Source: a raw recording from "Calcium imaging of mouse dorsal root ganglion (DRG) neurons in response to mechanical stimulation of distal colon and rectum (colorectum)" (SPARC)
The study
The authors harvest the colorectum with its spinal nerves and T12 to S1 DRGs, keep them in Krebs solution at 32–34°C, stimulate the colorectum mechanically and then chemically, and image the ganglia to locate responding neurons.

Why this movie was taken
It is one recording of many, made to survey mechanical and chemical sensitivity across ganglia. It shows the L1 DRG of mouse 20200923 (saline group), still connected to the colorectum. The file name indicates graded distension (steps from 15 to 60 mmHg); onset times are not recorded. VGLUT2 sensory neurons express GCaMP6f (brighter when calcium rises); only a small share of a ganglion's neurons serve the colon. Left: widefield fluorescence, reduced in size. Right: the same field, aligned, showing each spot's rise over baseline relative to its surroundings (black none, white 6%), lightly smoothed. It hides field-wide changes; focus shifts, movement or debris can light it up, and rings or crescents are probably dust. 175 frames, one in 7 of 1225, so brief events can be missed. No time stamps or reliable scale.

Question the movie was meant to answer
Do any neurons in this ganglion change their calcium signal during colorectal distension, and if so, where and when?

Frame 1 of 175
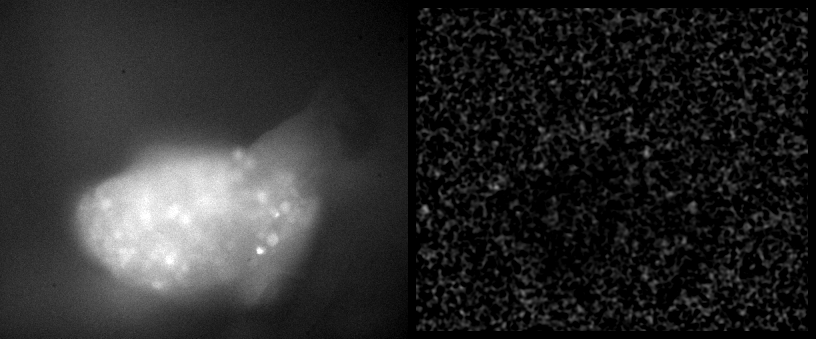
The L1 ganglion holds the cell bodies of sensory neurons, each with one axon that splits, one branch running to the periphery and the other toward the spinal cord. From other work, a few L1 neurons reach the colorectum through the lumbar splanchnic nerves, while most serve skin, muscle and other targets. When the gut wall is stretched, mechanically gated channels in their endings (Piezo2 is one candidate) depolarise them. Spikes travel to the ganglion, invade the cell body and open voltage-gated calcium channels, and GCaMP6f brightens as it binds the calcium. Graded distension therefore asks which of these neurons are stretch-sensitive and, ideally, at what pressure.

The ganglion now looks quiet. Its body glows from GCaMP6f at resting calcium, blurred by out-of-focus neurons, with single cell bodies standing out as round spots, most clearly where it narrows into paler tissue, probably nerve or root. Brightness alone does not mean firing: the few very bright, compact spots may be neurons with high expression or raised resting calcium, perhaps injured cells, or autofluorescent material. The relative-change map shows only fine speckle, inside and outside the ganglion, and no cell-sized rise stands out, so no neuron can yet be called active.

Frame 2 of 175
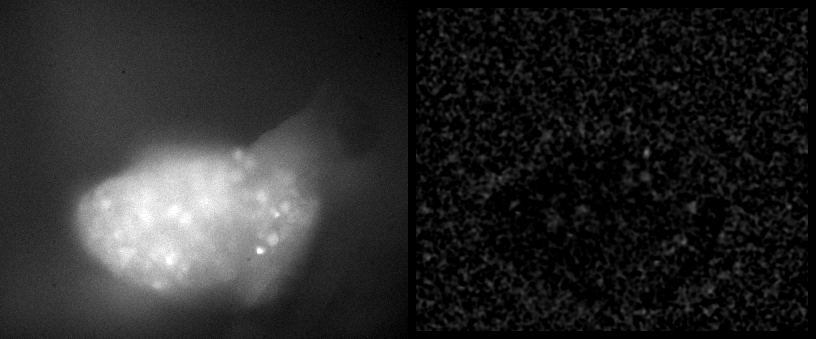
The ganglion's neurons stay at rest across this interval: the same cell bodies keep almost the same brightness and position, and no neuron shows a clear calcium rise. The speckle on the relative-change map has faded by about a quarter, equally on and off the tissue, so this is not a drop in calcium. It is more likely an effect of smoothing at the very start of the recording.

A few faint, roughly cell-sized patches within the ganglion and near its narrowing end recur from the previous frame, a little above the speckle. They could be slight differences from baseline in individual neurons, small focus offsets, or cells that have not yet bleached as much as their neighbours, and they would need to grow and then decay to count as responses.

This quiet fits a gut not yet distended, or distended below threshold, but with no pressure record and few colonic neurons expected here, it cannot separate those from a lack of responsive cells in view.

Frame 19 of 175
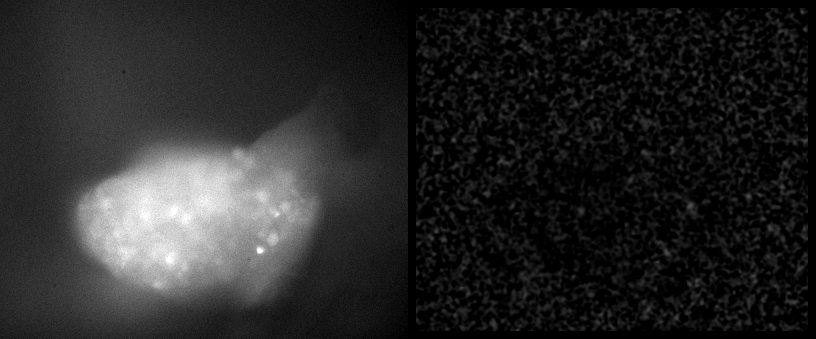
The ganglion makes a first small shift around frames 9 to 10, by roughly 0.2% of its length when measured against fixed dust specks, while its neurons stay at rest. Other distension recordings of this series, including one from a second mouse, jump at the same moment, and an L6 neuron in that mouse starts to brighten there. This is therefore probably the first pressure step, nominally 15 mmHg, pulling gently on the attached nerves.

No L1 cell body answers it with a calcium rise. The faint patches noted earlier do fall on cell bodies, one among the cluster where the ganglion narrows and others beside the small group at its margin next to the paler tissue. The one in the narrowing end is clearest near frames 5 to 6, drops to less than half as the tissue shifts around frame 10, and partly recovers by frame 19. A stretch afferent would be expected to brighten at onset, so this dip fits a change of position or focus better than firing.

There is thus no sign that stretch-evoked spikes reach these cell bodies, although brief transients could fall between sampled frames.

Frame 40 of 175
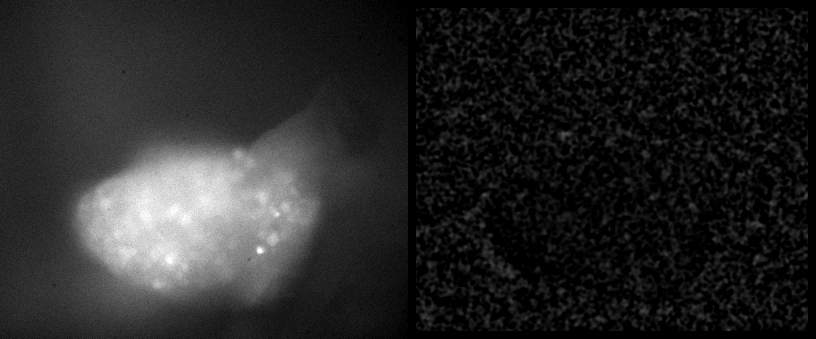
The ganglion's neurons still give no calcium response, but by frame 40 the tissue begins to shift again. A faint, continuous band of relative brightening follows the outer margin of the ganglion's broad end. Firing neurons would light up as separate round cell bodies, whereas a thin strip along the edge fits tissue moving or leaving focus, which alignment may not fully correct.

Before this the ganglion had crept part of the way back, at about frames 33 to 39, toward the position it held before frame 9. Other distension recordings in this series show a return near frame 33 and a new jump at 40 to 41, so the first pressure step probably ended here and the second, nominally 30 mmHg, is starting. In earlier work on a closely matching preparation each step lasted 5 s [PMC6513768].

The faint patch on a cell in the narrowing end strengthens slightly up to about frame 35 and weakens by frame 40 without vanishing. It keeps no clear relation to the step and builds into no transient, so no stretch-sensitive neuron can yet be identified.

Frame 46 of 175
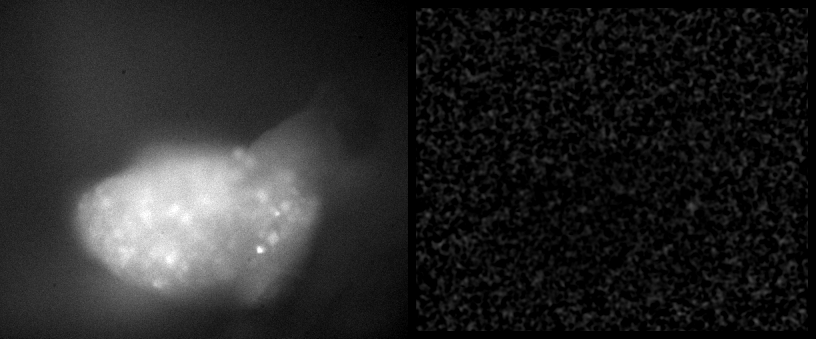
The ganglion has moved to a new position and is holding it, and its neurons still give no clear calcium transient. Measured against fixed dust specks, it shifts across its long axis by about 0.2 to 0.3% of its length between frames 40 and 44 and stays there to frame 46. The faint margin band comes and goes on top of this, weak at frame 42, back around 43 to 44 and gone by 46, so its flicker is not the tissue returning to rest. A held offset is what a distension step pulling on the nerves should produce, and the same jump at this frame in other distension recordings supports that reading.

Spontaneous gut contractions are a weaker explanation. In isolated mouse colon, motor complexes recur every 1 to 3 min [PMC4021129], and an earlier, closely matching preparation was bathed in nifedipine, which suppresses smooth muscle contraction [PMC6513768].

The faint patch on a cell in the narrowing end persists through these frames, slightly clearer around frame 46, without a rise and decay tied to the step. There is still no evidence of a stretch-evoked response.

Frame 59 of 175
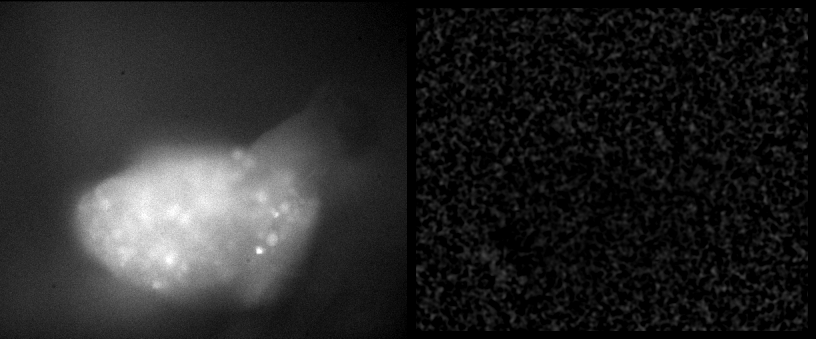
The ganglion stays displaced while its neurons remain at rest: no cell body shows a calcium rise of its own. Relative to fixed dust specks it keeps an offset of about 0.3% of its length across frames 47 to 59, as expected if the second distension step is being held.

On top of this offset a small rhythmic movement rides, seen as the faint brightening along the lower margin of the broad end, with a darker zone just inside, that is visible at frames 48, 55 and 59 but not at 50, 53 or 57. It repeats about every four sampled frames, and did so before the ganglion was displaced, so it is not caused by the step. If a step lasts 5 s, as in earlier work, that rhythm is roughly one cycle per 0.8 s, too fast for colonic motor complexes. Pulsing bath perfusion is a likely guess, although sparse sampling could disguise a faster rhythm.

A slowly adapting stretch afferent should fire throughout such a hold and light up as a separate round cell body. None does. The patch on the cell in the narrowing end instead dims after frame 50, which is the wrong direction for a response.

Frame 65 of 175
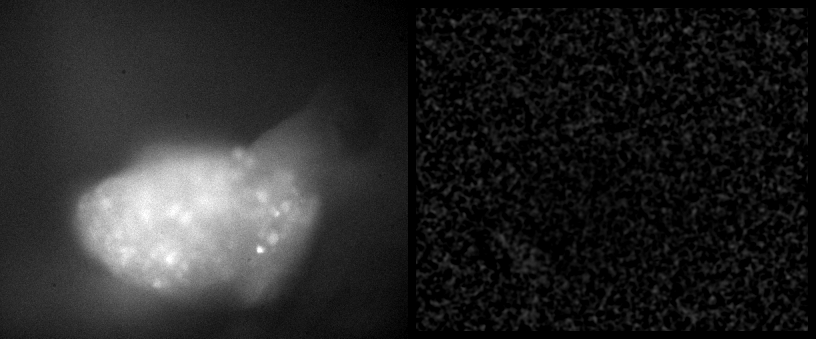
The ganglion starts to spring back from its held offset around frames 64 to 65, and its neurons give no distinct calcium response. The margin brightening at the broad end is still on the outer side around frames 62 to 63, but at 64 and 65 the arrangement reverses: the brighter strip lies just inside the ganglion, with a darker strip on its outer side. A bright tissue edge that moves one way brightens outside and darkens inside, and moving back reverses both, so the reversal fits movement.

The offset has lasted about 24 sampled frames, and other distension recordings of this series reverse at the same point, so this is probably the release of the second pressure step.

Some cell bodies do lie beneath the inner strip, so a weak rise in several of them cannot be excluded from one frame. However, the strip is elongated along the margin, barely exceeds the speckle and does not resolve into separate round cells. No stretch-sensitive neuron is identified.

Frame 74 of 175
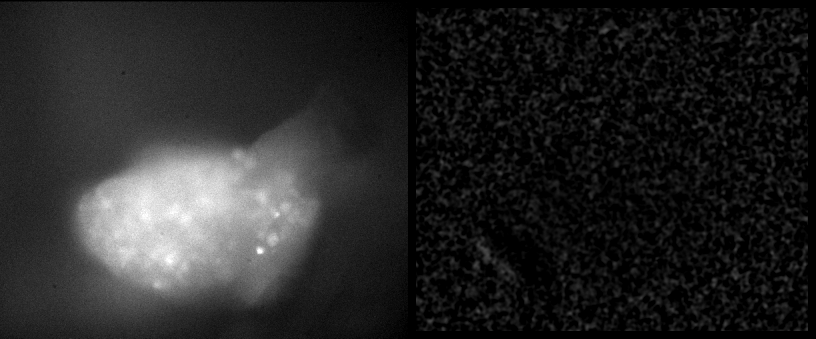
The ganglion recoils to rest and is then displaced again, while its neurons show no calcium response. From about frame 66 to 72 it sits back near its undisplaced position, and the strip just inside the lower margin of the broad end is clear at 68, fading and lost by 71. At frame 73 it jumps away once more, and by 73 and 74 the edge pattern has flipped, with a thin band along the outer edge and a dark zone inside it.

Because inner and outer brightening replace each other along the same edge as the tissue moves, movement explains both. This weakens the alternative that several neurons beneath the inner strip were briefly raising calcium: none appeared as a separate round cell.

The pause lasts about eight sampled frames, and other distension recordings of this series jump at the same frame, so a third step, nominally 45 mmHg, has probably begun. Such pressure is above the roughly 20 mmHg considered noxious in mouse colorectum [PMC6513768], so high-threshold afferents could now join in. None has brightened so far, though a weak response near this edge could be masked.

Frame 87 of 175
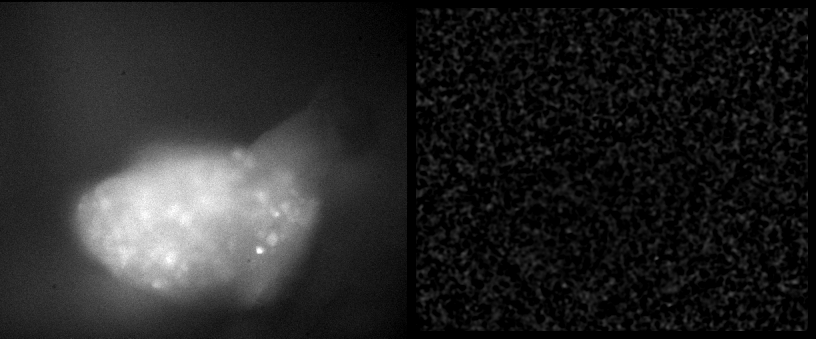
The ganglion remains displaced, further than before, while its neurons stay at rest. Against fixed dust specks the offset reaches about 0.5% of its length by frame 77, roughly twice that of the previous step, and holds to frame 87. Tiny points, smaller than cell bodies and lying on dust specks, also appear on the relative-change map, as they would if the tissue had moved beneath fixed dust. A larger, sustained pull fits a third, stronger distension step.

The band along the broad end's lower margin keeps flickering, lost at frame 76, back at 78, weaker at 81 and hardly distinguishable by 87. Because the offset persists throughout, this is the small rhythmic movement riding on it and not a return to rest.

Slowly adapting stretch afferents, known from other colorectal recordings, fire during a held step and could keep somatic calcium raised across several samples. No such rise appears: no cell body brightens on its own, and the patch in the narrowing end, visible earlier, has disappeared since the shift. Brief or weak firing could still be missed.

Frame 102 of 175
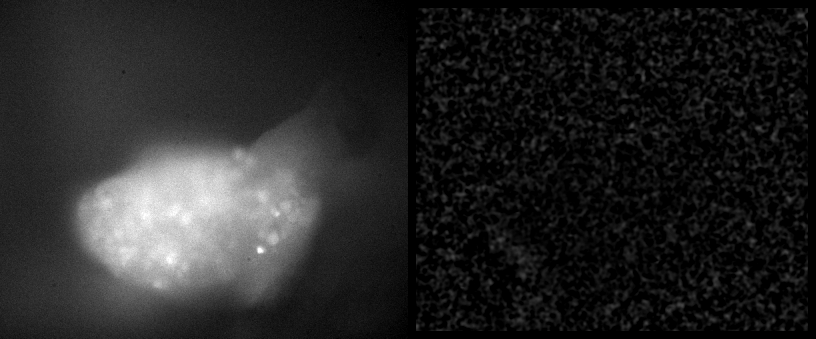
The ganglion holds its displacement until about frame 97 and then springs back, while its neurons stay at rest. Tiny points on fixed dust specks mark the displaced state at frames 89 and 95. From 98 to 102 the offset collapses quickly at first and then more gradually, as a stretched, elastic nerve attachment might when released.

A strip brightens just inside the lower margin of the broad end at frame 99, with darkening along its outer side, and persists more diffusely at 102. This is the same arrangement that followed the previous return, and it again fits a tissue edge moving. By 102 it is less distinct, so a weak calcium rise in neurons beneath it is harder to exclude, but no separate round cell body emerges. The cluster in the narrowing end also stays quiet.

The hold has lasted about 25 sampled frames, as long as the one before, and other distension recordings release at the same point. Two equal holds of increasing size favour successive pressure steps over contractions or bath flow. No stretch-sensitive neuron has responded to either.

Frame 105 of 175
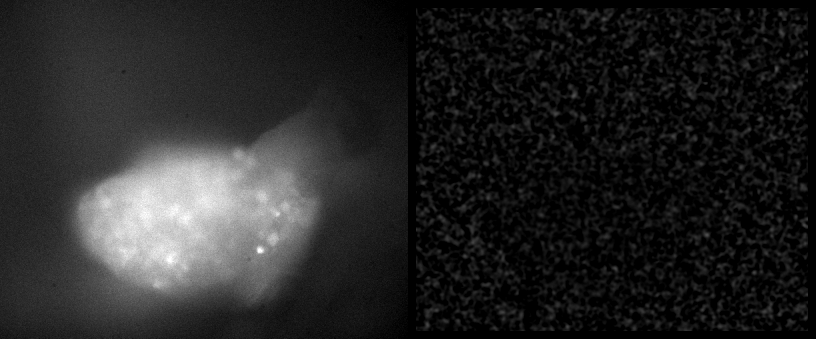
The ganglion rests close to its undisplaced position after the release, and its neurons stay quiet. The diffuse strip inside the broad end's lower margin is only a trace at frame 103 and gone by 104, and at 104 and 105 a very faint brightening may lie along the outer edge instead. The tissue itself hardly moves between 102 and 105, so this exchange belongs mostly to the small rhythmic movement that repeats about every four sampled frames. The cell bodies keep their resting GCaMP6f glow, and the cluster in the narrowing end gives no transient.

Losing the strip does not by itself rule out calcium, because GCaMP6f can dim once firing stops. But no round cell body emerged as it faded, and the strip flickers in step with the movement. Nor is there an after-discharge: a neuron strongly driven by the preceding step could have stayed bright into this pause, as an L6 neuron did in another recording of this series. No distension response is identified.

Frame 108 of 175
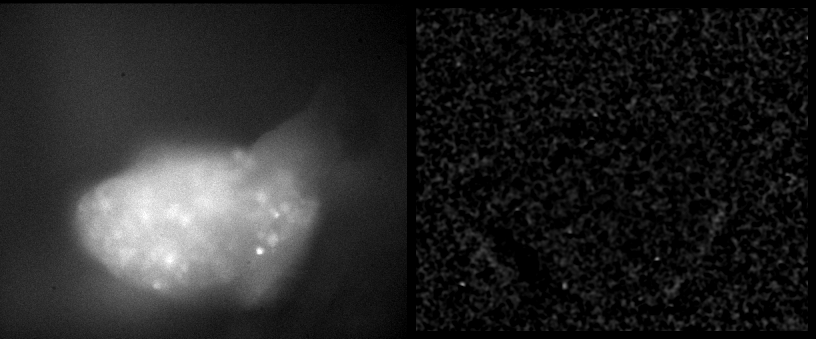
The ganglion is pulled aside more strongly than at any time so far, and its neurons still give no distinct calcium response. Between frames 105 and 108 it shifts across its long axis by nearly 1% of its length relative to fixed dust specks. The outer band along the lower margin of the broad end, with the dark zone inside it, is back by 107 and stronger at 108. Other distension recordings of this series jump at the same frame, so this is probably the onset of the highest step, nominally 60 mmHg, transmitted through the attached nerves.

The far edge of the narrowing end and the tip of the paler tissue now brighten faintly too. At 107 the first looks like a patch about the size of a cell, but by 108 it stretches along the edge, as movement or softening would produce. A weak rise in a neuron there is not excluded.

The tiny points at 107 and 108 are smaller than cell bodies, and some lie off the ganglion on fixed dark specks. They are dust displaced relative to the aligned tissue, and sharper than during the previous hold because the shift is larger.

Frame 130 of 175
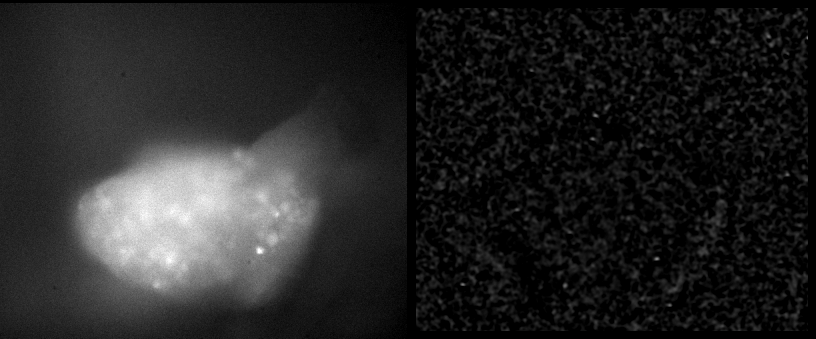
The ganglion stays displaced by about 1.2% of its length from roughly frame 110 to 130, the largest and steadiest offset yet, and its neurons still give no distinct calcium response. The hold lasts about 25 sampled frames, like the two before it, and each has been larger than the last, as expected of rising pressure steps pulling on the nerves. The dark zone inside the broad end's lower margin keeps flickering with the small rhythmic movement.

Slowly adapting and high-threshold stretch afferents should be driven hardest now, so sustained brightening deserves a close look. The far edge of the narrowing end brightens down to the tip of the paler tissue, but as a strip, with no round cell separating from it. A faint, roughly cell-sized patch near the border with the paler tissue also brightens, by about 2%, as the tissue shifts. Over the same frames a cell body at the opposite margin dims by about 3%.

Opposite changes on the two sides fit a tilt or focus change better than firing. By comparison, a neuron in an L6 recording of this series rose about 10%, which would have been obvious here. A response of 1 to 2% in this ganglion could be hidden.

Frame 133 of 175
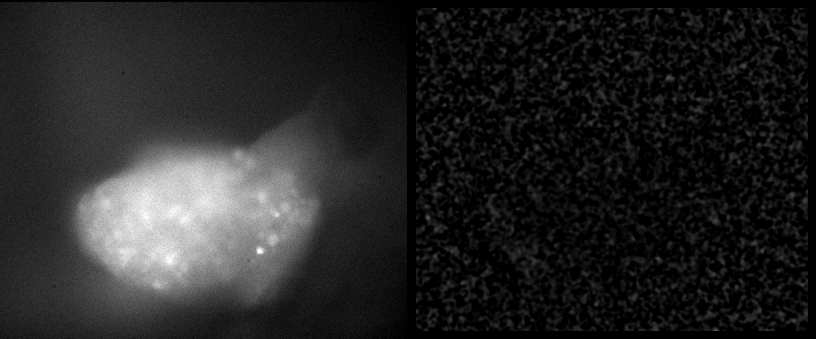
The ganglion springs back from its largest offset within about three sampled frames, probably because the strongest distension step is released, and its neurons give no distinct calcium response. The strip along the narrowing end's far edge and the tiny dust points weaken together at frame 131 and are nearly gone by 132. Dust cannot carry a calcium signal, so their joint loss supports displacement as the cause of both. The ganglion stops short of rest, with roughly a fifth of the offset left at 133, as if the nerve and tissue relax elastically.

At 132 and 133 a diffuse strip lies just inside the broad end's lower margin, with darkening outside it, as after the earlier releases. A patch of roughly cell size within it at 132 spreads into its surroundings at 133, so it does not hold up as one neuron's transient.

The faint patch near the paler tissue that had brightened during the hold fades with the tissue's return, and the cell at the opposite margin that had dimmed recovers. Changes that follow the displacement this closely argue against stretch-driven calcium, which lingered for many samples in the responding L6 neuron of another recording. Other distension recordings release at this frame too.

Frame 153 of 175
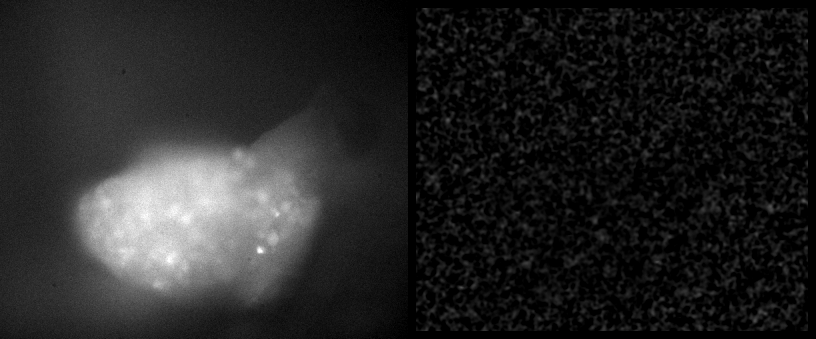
The ganglion relaxes slowly back to its undisplaced position, and its neurons still give no distinct calcium response. The remaining offset shrinks from about a quarter of a percent of its length at frame 134 to almost nothing by 147 to 153. Such creep after a fast recoil fits stretched nerve and connective tissue relaxing once distension ends.

The strip just inside the broad end's lower margin, with a dark zone outside it, is strong at frame 136 and flickers on at 140, 143 to 144, 147 to 148 and 151 to 152, fading between. It repeats about every four sampled frames, like the flicker earlier in the recording. Neurons firing after release would not be expected to darken the tissue outside them in the same rhythm, and no round cell body separates from the strip.

A faint, roughly cell-sized patch deeper in the ganglion appears as the tissue returns, from about frame 131, and persists to 153, a little above the speckle and about 1% brighter than during the hold. It was also slightly brighter in the pause before that step, so it probably follows position or focus, although a weak rise after release is not fully excluded.

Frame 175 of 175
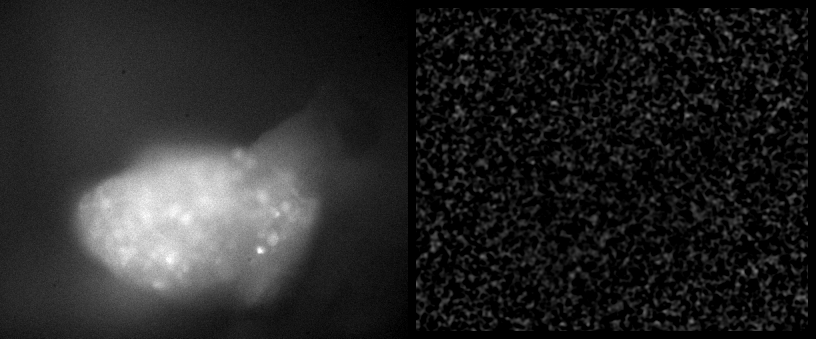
The ganglion ends the recording at its undisplaced position, and its neurons stay at rest. It shows no further step-like shift. The weak brightening just inside the broad end's lower margin keeps returning about every four sampled frames, for example at 155, 159, 162 to 163, 166 to 167 and 170 to 171, so the small rhythmic movement continues after distension has probably ended. No round cell separates from it. The faint patch deeper in the ganglion persists without forming a clear rise and decay. The speckle that strengthens at 175, on and off the tissue as at frame 1, is probably less smoothing at the ends of the recording.

Across the movie the ganglion's resting glow falls gradually by about 6 to 8%, a slow decline that fits bleaching and is not a neuronal response.

No neuron shows a convincing response to distension, even though four step-like displacements suggest that the stimulus reached the nerves. Colonic afferents may be absent from view, lie too deep, or fire too weakly. In an earlier study of L5 to S1 ganglia, almost all colorectal afferents found lay in L6 and S1 [PMC6513768]. Brief transients between samples, or weak ones masked by movement, remain possible, so this is no proof that L1 lacks stretch-sensitive neurons.

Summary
The L1 ganglion's sensory neurons carry signals from peripheral tissues to the spinal cord. From other work, stretch of the gut wall opens mechanically gated channels in colonic endings. The resulting spikes can invade the cell body and raise calcium, which GCaMP6f reports. Here no cell body shows a distinct rise and decay. The resting glow only fades gradually, by about 6 to 8%, as bleaching would. A faint patch on a cell in the narrowing end weakens as the tissue shifts and never builds.

The ganglion itself does respond mechanically. Measured against fixed dust specks, it is displaced in four steps, at about frames 9–33, 41–65, 73–97 and 105–130. The first is slight; the next three reach about 0.3, 0.5 and 1.2% of its length, and it recoils after each. Other distension recordings of this series, from this ganglion and from another mouse, step at the same frames. These are therefore probably the 15, 30, 45 and 60 mmHg steps pulling on the attached nerves. A smaller flicker, about every four sampled frames, runs throughout.

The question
The movie answers partly. No neuron in view shows a convincing calcium response during any of the four inferred steps. Frame 59 lies in the second step and frame 87 in the third, with no cell lighting up. Frame 120, in the fourth, shows edge strips and dust points, which fit displacement rather than firing. The same measurement readily finds a neuron in an L6 recording that rises about 10% at the first step, so a response of that size would have been seen here.

This is not proof that L1 lacks stretch-sensitive neurons. The step times are inferred from movement, with no pressure record. Six of every seven frames are unseen, deep cells are blurred, and changes of 1 to 2% could be hidden by movement, especially near the margins. A field-wide calcium change would also be hidden on the relative-change map.

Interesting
1. The ganglion seems mechanically coupled to the gut, moving further at each step and creeping back after release. I am confident of the displacement and its shared schedule, and fairly confident that distension causes it. Pull on the nerves is the likely route, but movement of the chamber or valves could contribute. Recording pressure with the images, then repeating the steps after cutting the nerve, would test this.

2. A small rhythm continues with and without displacement. If each step lasts 5 s, as in earlier work [PMC6513768], it is about 0.8 s per cycle, much faster than colonic motor complexes, which recur every 1 to 3 min [PMC4021129]. Pulsing perfusion is my guess; sparse sampling could disguise the true rate. Stopping the pump briefly and analysing all 1225 frames would test it.

3. The neurons show no clear transients, spontaneous or evoked. Confidence is good for large, lasting ones and low for brief ones. A faint patch near the paler tissue brightens by about 2% during the fourth step while a cell at the opposite margin dims, which suggests tilt or focus. Electrical stimulation of the nerve, high potassium, and a second, calcium-insensitive fluorophore to separate focus from calcium would test detection.

